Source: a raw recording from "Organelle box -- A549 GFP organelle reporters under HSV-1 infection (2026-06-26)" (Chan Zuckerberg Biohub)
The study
Live human lung adenocarcinoma A549 cells, each well carrying one GFP-tagged organelle marker, are left uninfected or given mCherry-tagged herpes simplex virus 1 (HSV-1) at MOI 3 and imaged on a spinning-disk confocal.

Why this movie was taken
It is one of 32 infected fields (wells B1, C1) for this marker, alongside 9 uninfected control fields (A1), collected to record organelles and cell state over time. This field is from infected well C1. Top left: GFP-tagged NPM1, a nucleolus marker (maximum projection, which may not span the cells' whole depth). Top right: label-free phase, one plane, reconstructed from brightfield. Bottom left: viral mCherry, which fills infected cells, one plane. Bottom right: Hoechst (DNA), one plane. Seven frames at 0, 3, 6, 9, 12, 15 and 18 h after virus addition; 0.352 µm per pixel. Fluorescence has gamma 0.7 and fixed contrast; the brightest parts can saturate. There is no correction for bleaching, drift or focus. Cells can move, divide or detach unseen between frames. Fields of one well may overlap and are not independent replicates. The field was not chosen for what it shows.

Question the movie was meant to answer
Do the NPM1 signal, DNA stain, cell shape and viral mCherry change over 18 h after HSV-1 is added, and if so when and in which cells?

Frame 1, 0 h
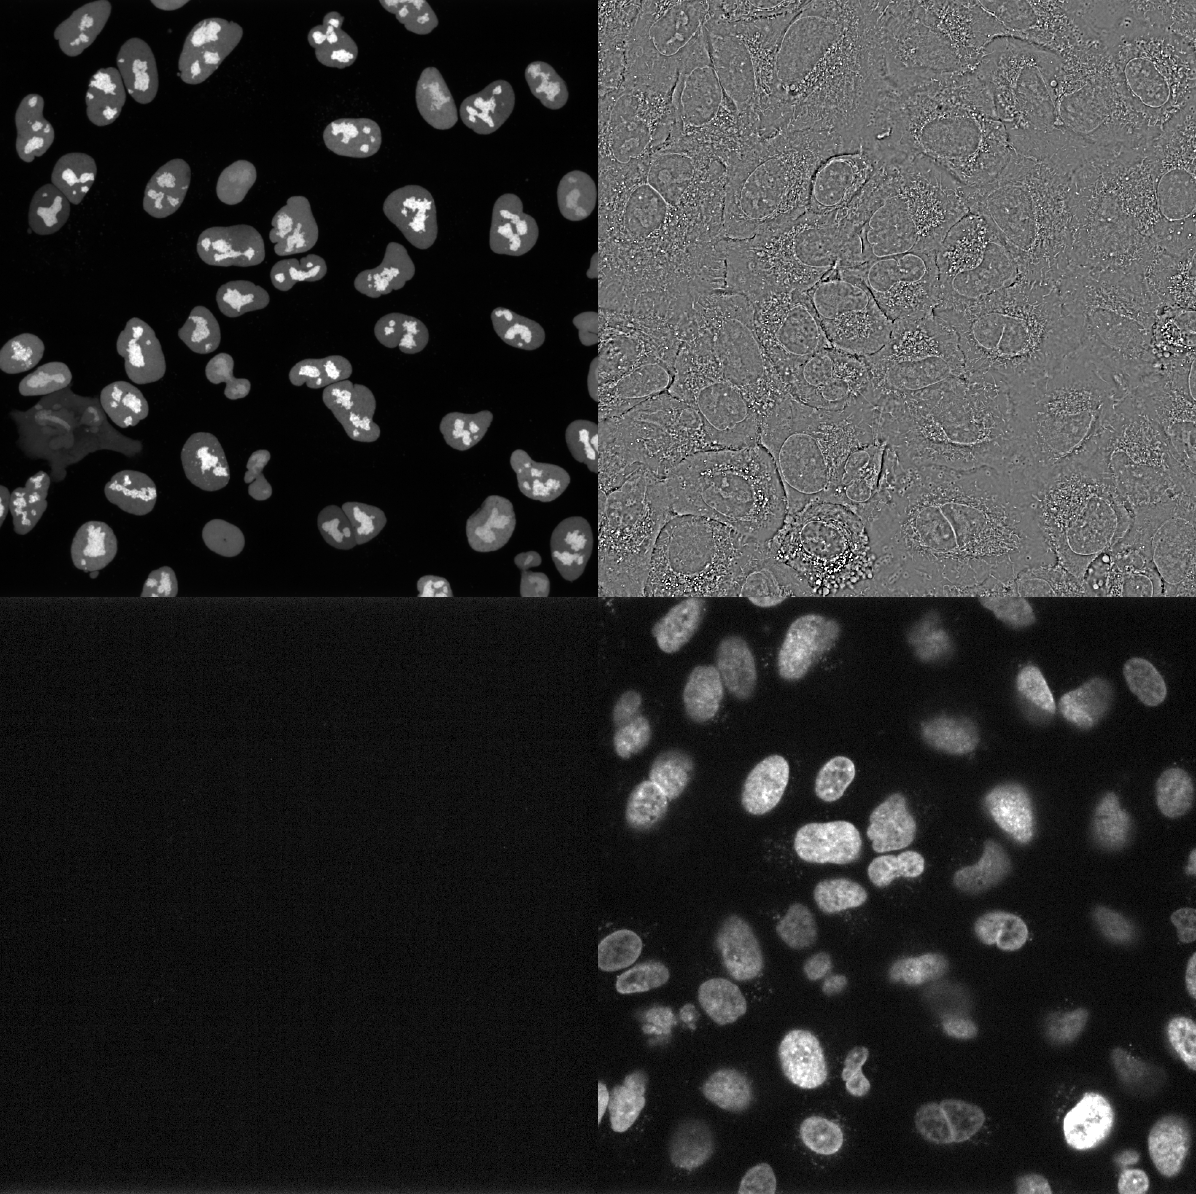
These A549 lung carcinoma cells form a nearly confluent, flat epithelial sheet, and GFP-NPM1 reports the state of their nucleoli. NPM1 is an abundant, mobile protein that concentrates in the granular component, where ribosomal subunits are assembled, and exchanges with a nucleoplasmic pool. That condensation depends on ongoing rRNA production, so its shape reflects nucleolar activity. HSV-1 delivers its genome through nuclear pores, transcribes it with host RNA polymerase II and builds replication compartments in the nucleus. In other work these compartments push host chromatin to the nuclear edge (PMC6832731), and NPM1 is redistributed out of nucleoli, with the viral protein UL24 sufficient to do it (PMC3019417). The movie probes whether and when this happens here, with mCherry reporting viral gene expression.

At 0 h no cell shows mCherry, as expected before viral genes are expressed. Most nuclei hold bright, irregular, often multilobed NPM1 bodies over a dimmer nucleoplasm, consistent with active ribosome production, and Hoechst fills them with finely textured chromatin. The population is already mixed: a few nuclei, some small or lobed, carry mostly diffuse NPM1, and paired nuclei can differ in NPM1 level. One spread cell has faint NPM1 throughout its cytoplasm and DNA in several clumps. It has probably just left mitosis abnormally, because in the uninfected fields NPM1 also fills the cytoplasm of dividing cells and new daughters. These differences predate detectable infection and should not later be credited to the virus.

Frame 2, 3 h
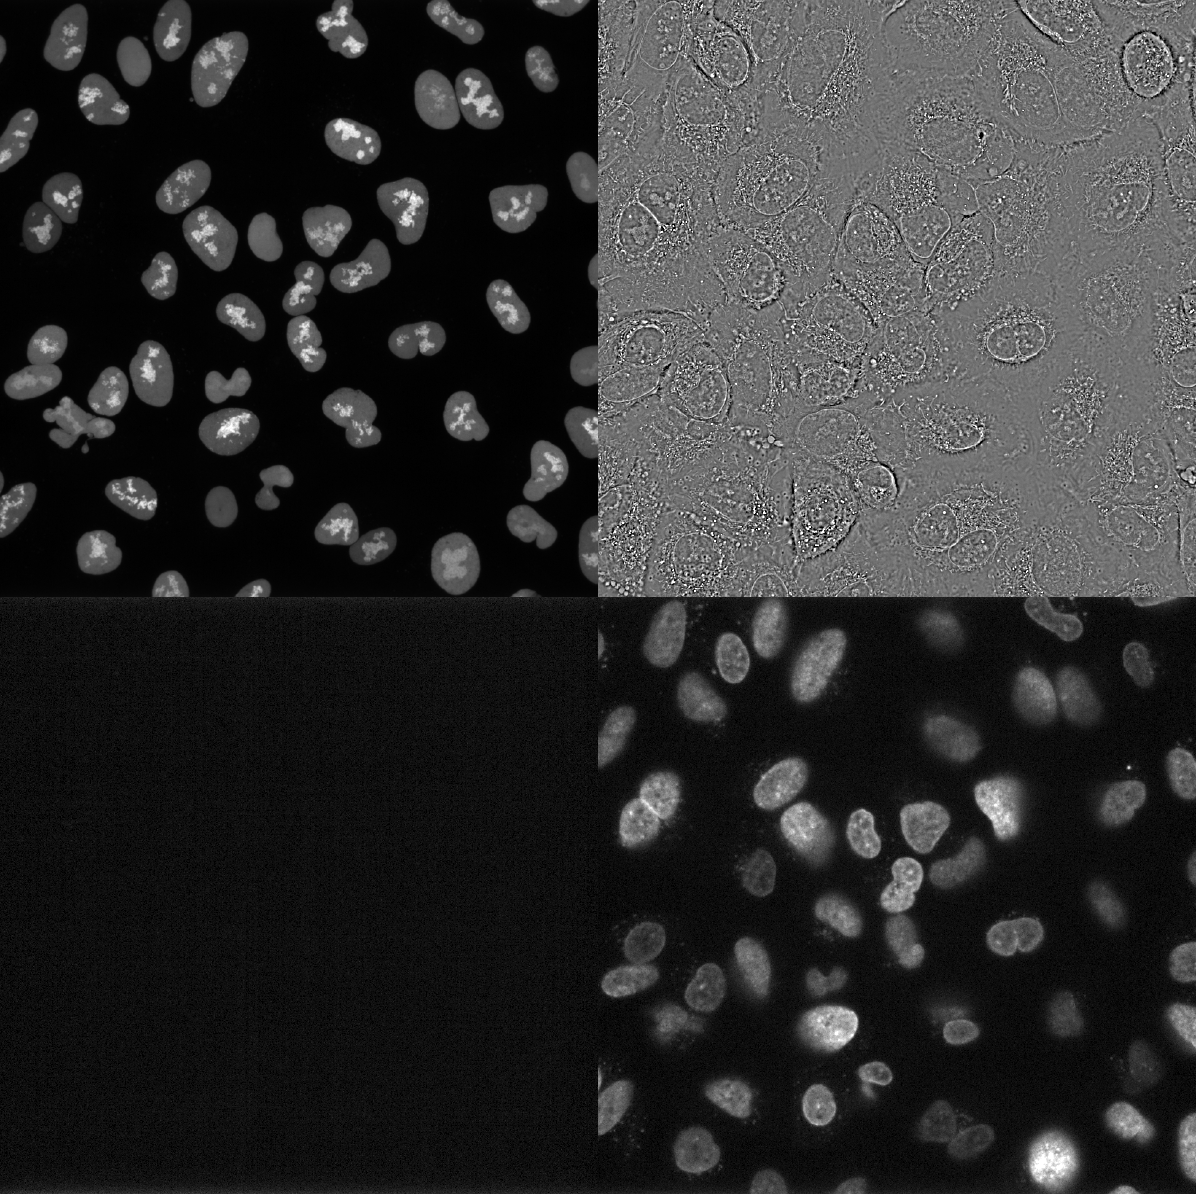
Nucleoli across the sheet are loosening before any cell shows mCherry. In most nuclei, the chunky NPM1 bodies of 0 h have become ragged, granular clusters, and their share of a typical nucleus falls from about 26% to 20%. The three uninfected fields examined keep chunky bodies and a stable share over the same interval, so Hoechst, imaging or bleaching alone does not explain the change. It is probably an early effect of HSV-1, although a response to the virus stock itself is not excluded. The virus could act by diverting RNA polymerase II, whose inhibition by drugs disrupts nucleoli in other work (PMC8293466), or through early viral proteins. The nucleoplasm does not brighten measurably, so the granular component is breaking up more clearly than it is emptying. The response is uneven: one nucleus near the top keeps compact, smooth bodies, and the already diffuse nuclei remain diffuse.

Hoechst shows no consistent push of chromatin to the nuclear edge, and most of the sheet stays spread. One cell near the upper right has already rounded up, with a smaller nucleus and granular NPM1, so its shape changes without detectable mCherry. The cell with cytoplasmic NPM1 now appears to hold it in a lobed nucleus, consistent with an envelope reassembled after a faulty division.

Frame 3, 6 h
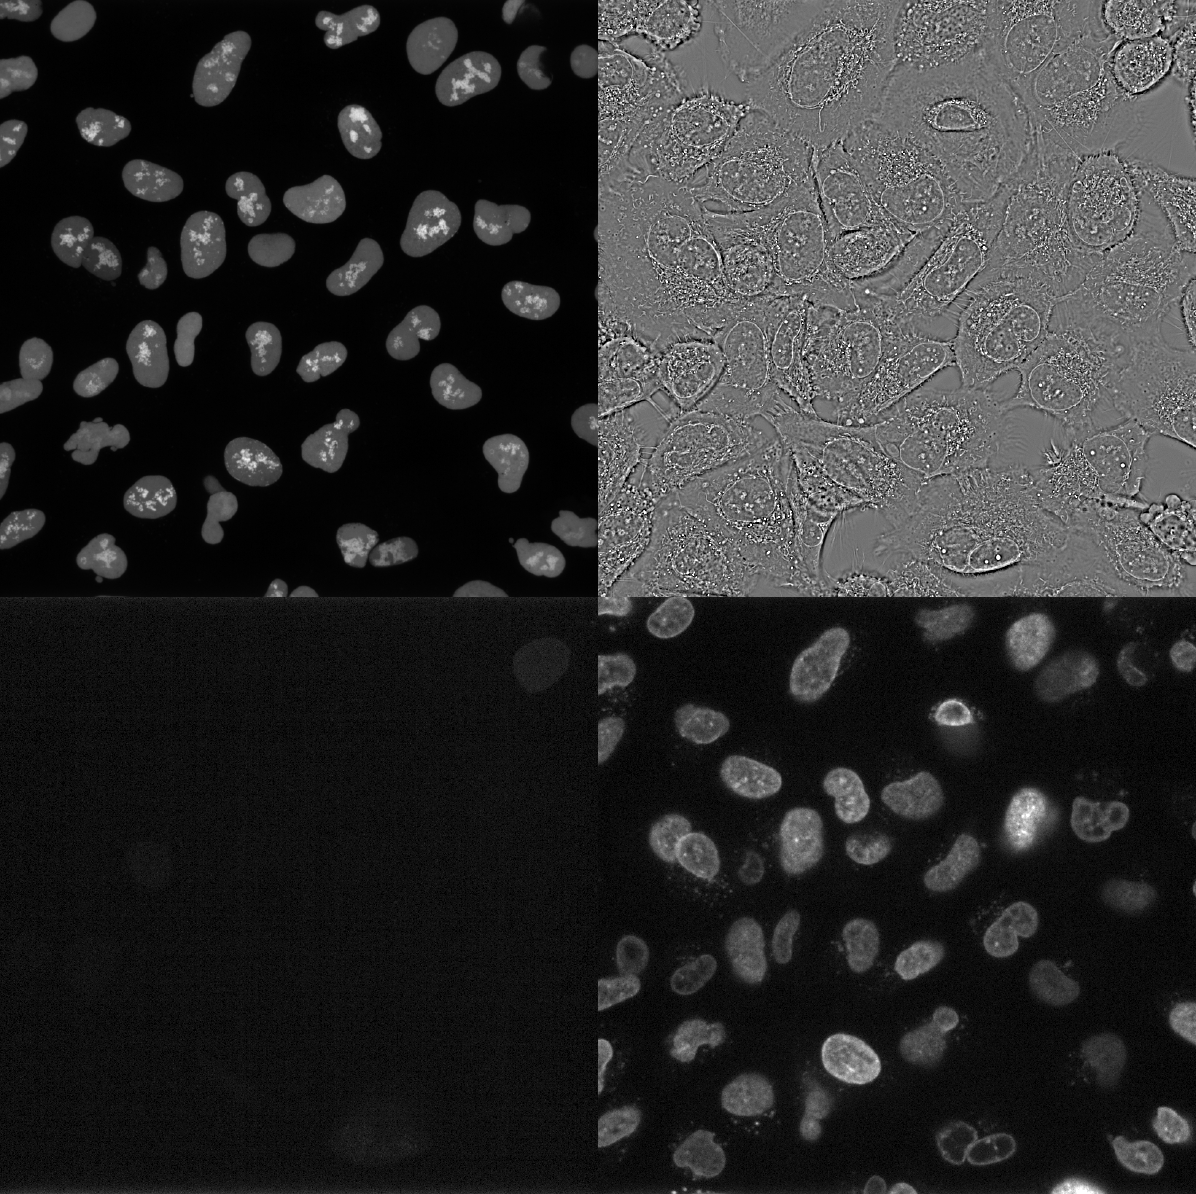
HSV-1 has now taken hold in a few cells, and their nuclei are being rebuilt. mCherry is first detectable, though faint, in three cells. The rounded cell near the top right, already round at 3 h, has a crescent-shaped nucleus with little remaining nucleolar NPM1. Its Hoechst outline follows the same crescent, so the dark bay beside it lies outside the nucleus: the nucleus is indented rather than hollowed. The binucleate cell near the bottom shows true clearing. Hoechst forms rims in both nuclei, where both held clustered nucleoli at 3 h, and coarse patches of NPM1 lie within the Hoechst-poor interiors. The small nucleus at mid-left is shrunken with weak nucleoli. The cleared interiors are probably viral replication compartments displacing chromatin, but they do not exclude NPM1 as a whole.

Several nuclei without clear mCherry also show Hoechst-poor interiors, so remodelling may precede detectable reporter. Elsewhere nucleoli continue to break into finer granules, while the nucleus with compact bodies keeps them. Gaps opening in the sheet show that cells are retracting or losing adhesion, including mCherry-negative ones. In the uninfected fields gaps close over the same hours and nucleoli stay chunky, so general culture or imaging stress is an unlikely cause and early infection a likely one.

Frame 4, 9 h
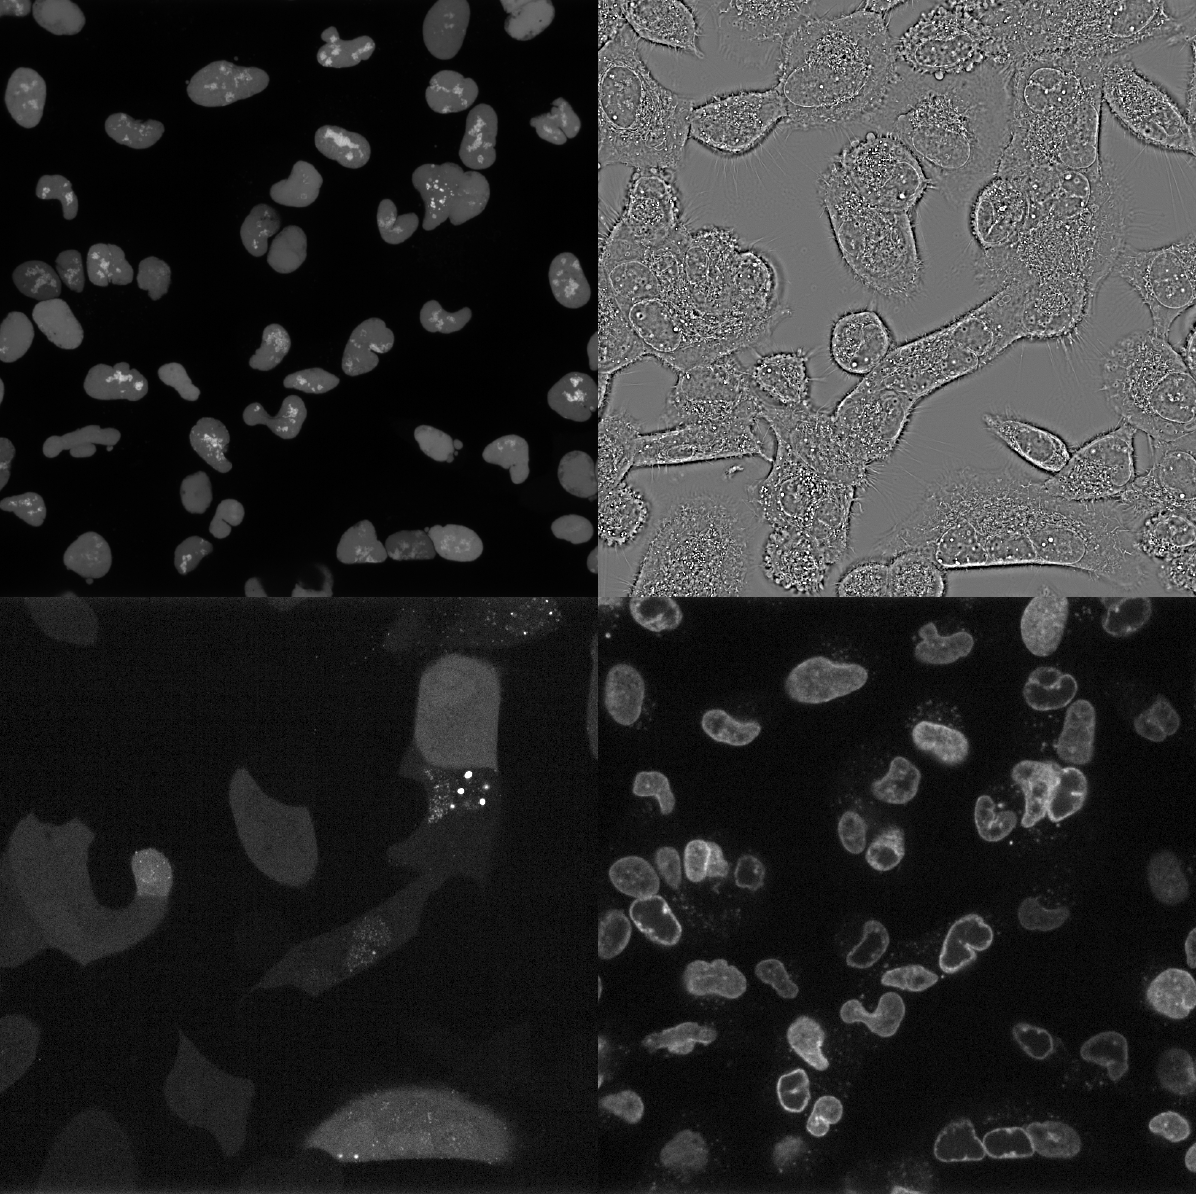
Infection now dominates many cells, and their host nuclei are losing normal organisation. About half of the nuclei now lie in mCherry-positive areas, at very uneven levels, so infection is advancing asynchronously. About half of all nuclei have Hoechst rims around cleared interiors, probably expanding viral replication compartments. Several of these hold diffuse NPM1 with only small residual granules, although the projection could include NPM1 from other depths. Nucleolar loss is not tightly tied to mCherry: a bright cell near the upper right keeps NPM1 clusters despite a Hoechst rim, while a spindly cell with a rim has barely detectable mCherry. The mCherry-negative nucleus with compact bodies retains them.

The sheet has retracted into islands and cords, leaving fine fibres at many edges, so adhesion is weakening even in mCherry-negative cells. The uninfected sheets instead keep filling in, which points to infection as the driver. The bottom binucleate cell now appears to contain a third nucleus with more NPM1; fusion is possible, but overlap is not excluded. The unequal NPM1 of the original pair was already present at 0 h.

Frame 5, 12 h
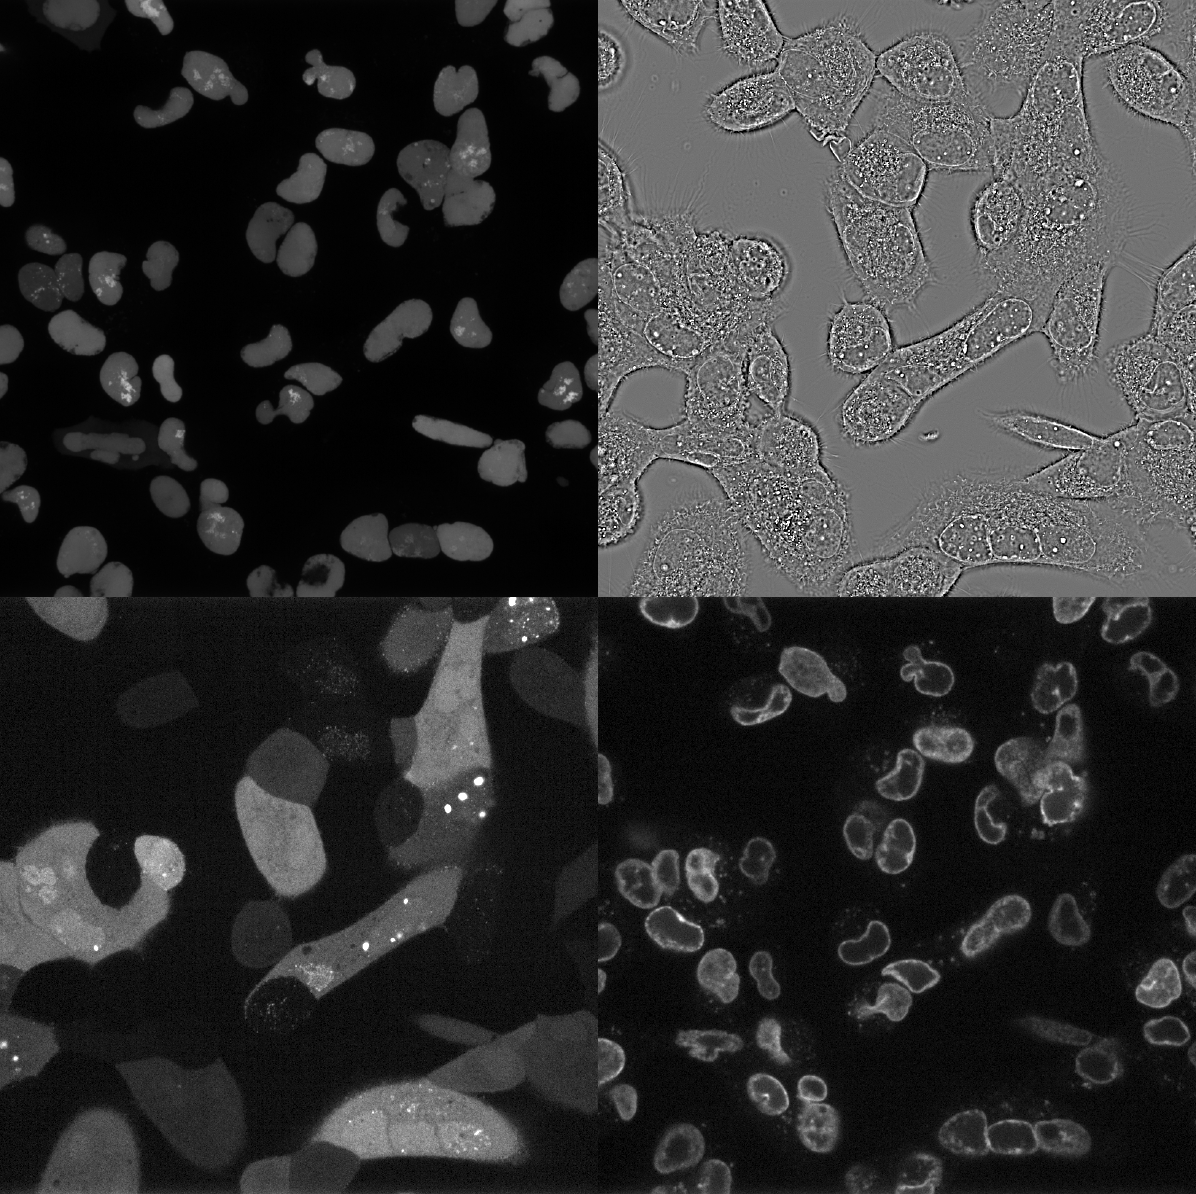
Viral gene expression has accelerated and spread: cells already expressing mCherry are much brighter, and the share of nuclei in mCherry-positive areas has risen from about half to more than four in five. The newcomers could be slower first-round infections or cells infected by progeny virus. Most nuclei now have Hoechst rims around cleared interiors, consistent with growing replication compartments, and diffuse NPM1. In some bright cells mCherry is now stronger in the nuclei than in the cytoplasm.

Nucleolar loss now follows mCherry more closely. Several cells without clear cytoplasmic mCherry, including those wrapped by or pressed against bright neighbours, keep NPM1 clusters, and one near the top left also keeps finely textured chromatin. The coupling remains loose: the bright upper-right cell retains some clusters, while the compact-bodied nucleus near the top loses most of its bodies with only speckled mCherry.

Nuclear containment of NPM1 begins to fail. An mCherry-positive cell at the top-left edge now has NPM1 in its cytoplasm, although Hoechst still outlines its nucleus with a rim, so this is not division. The lobed-nucleus cell also shows cytoplasmic NPM1 again, with mCherry only barely detectable. Leaky envelopes or failed import could explain both. The third nucleus in the bottom cell has gained a rim and shares its mCherry-filled outline, favouring one multinucleate cell. Retraction continues modestly, with cell-free area rising from roughly 14% to 19%.

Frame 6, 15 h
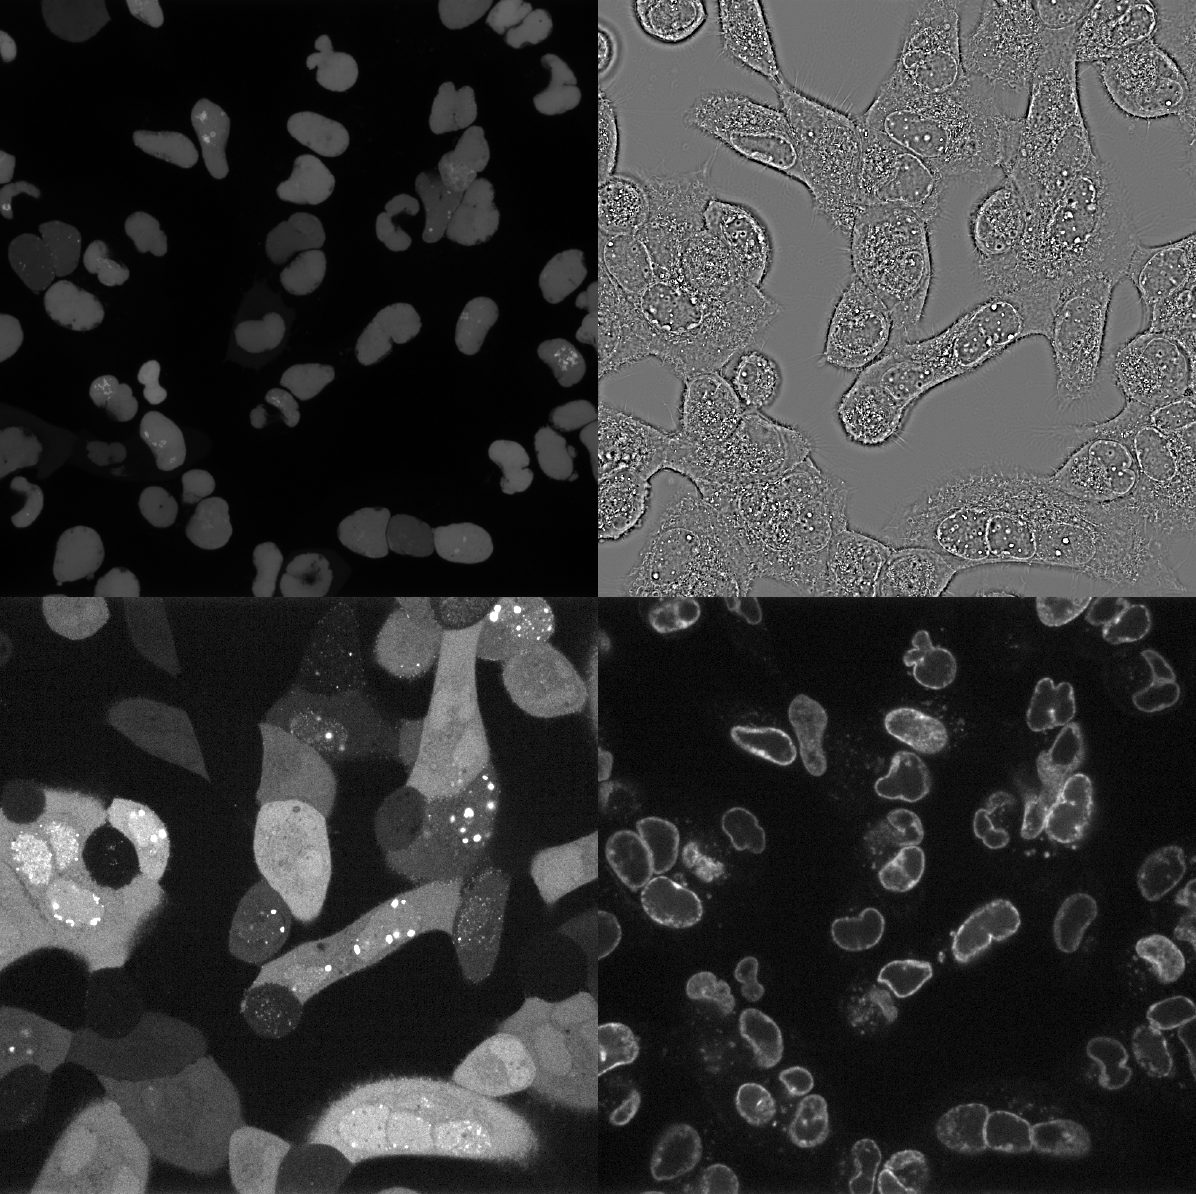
Infection moves into a late, nearly field-wide stage. Established cells brighten further, and several that had only mCherry speckles at 12 h now fill with it. In many infected cells mCherry is enriched in the nucleus and gathers into growing foci within or around it, some coinciding with dense spots in phase. These may be viral protein assemblies or aggregates, which the reporter alone cannot distinguish.

Nucleoli keep dissolving: the bright upper-right cell, long an exception, has lost most of its NPM1 clusters. The cell near the top left without clear mCherry still keeps a few bodies and unmarginated chromatin, supporting a link to infection stage. Uninfected nuclei keep chunky NPM1 bodies at this time.

Nuclear containment is failing in more cells. The top-left cell that leaked at 12 h has rounded up with NPM1 spread almost evenly through it, and cytoplasmic NPM1 is newly visible in three mCherry-positive cells: a central one, one at the lower-left edge and one at the bottom edge. Their chromatin is not condensed as in mitosis, so a leaky envelope or failed import is likelier than division. The lobed-nucleus cell stays leaky and now has clear, still dim, mCherry. Two mCherry-dark cells look stressed, one rounded beside the lower-left island and one, with only mCherry speckles, enclosed by bright neighbours with crumpled chromatin, so damage need not await the reporter.

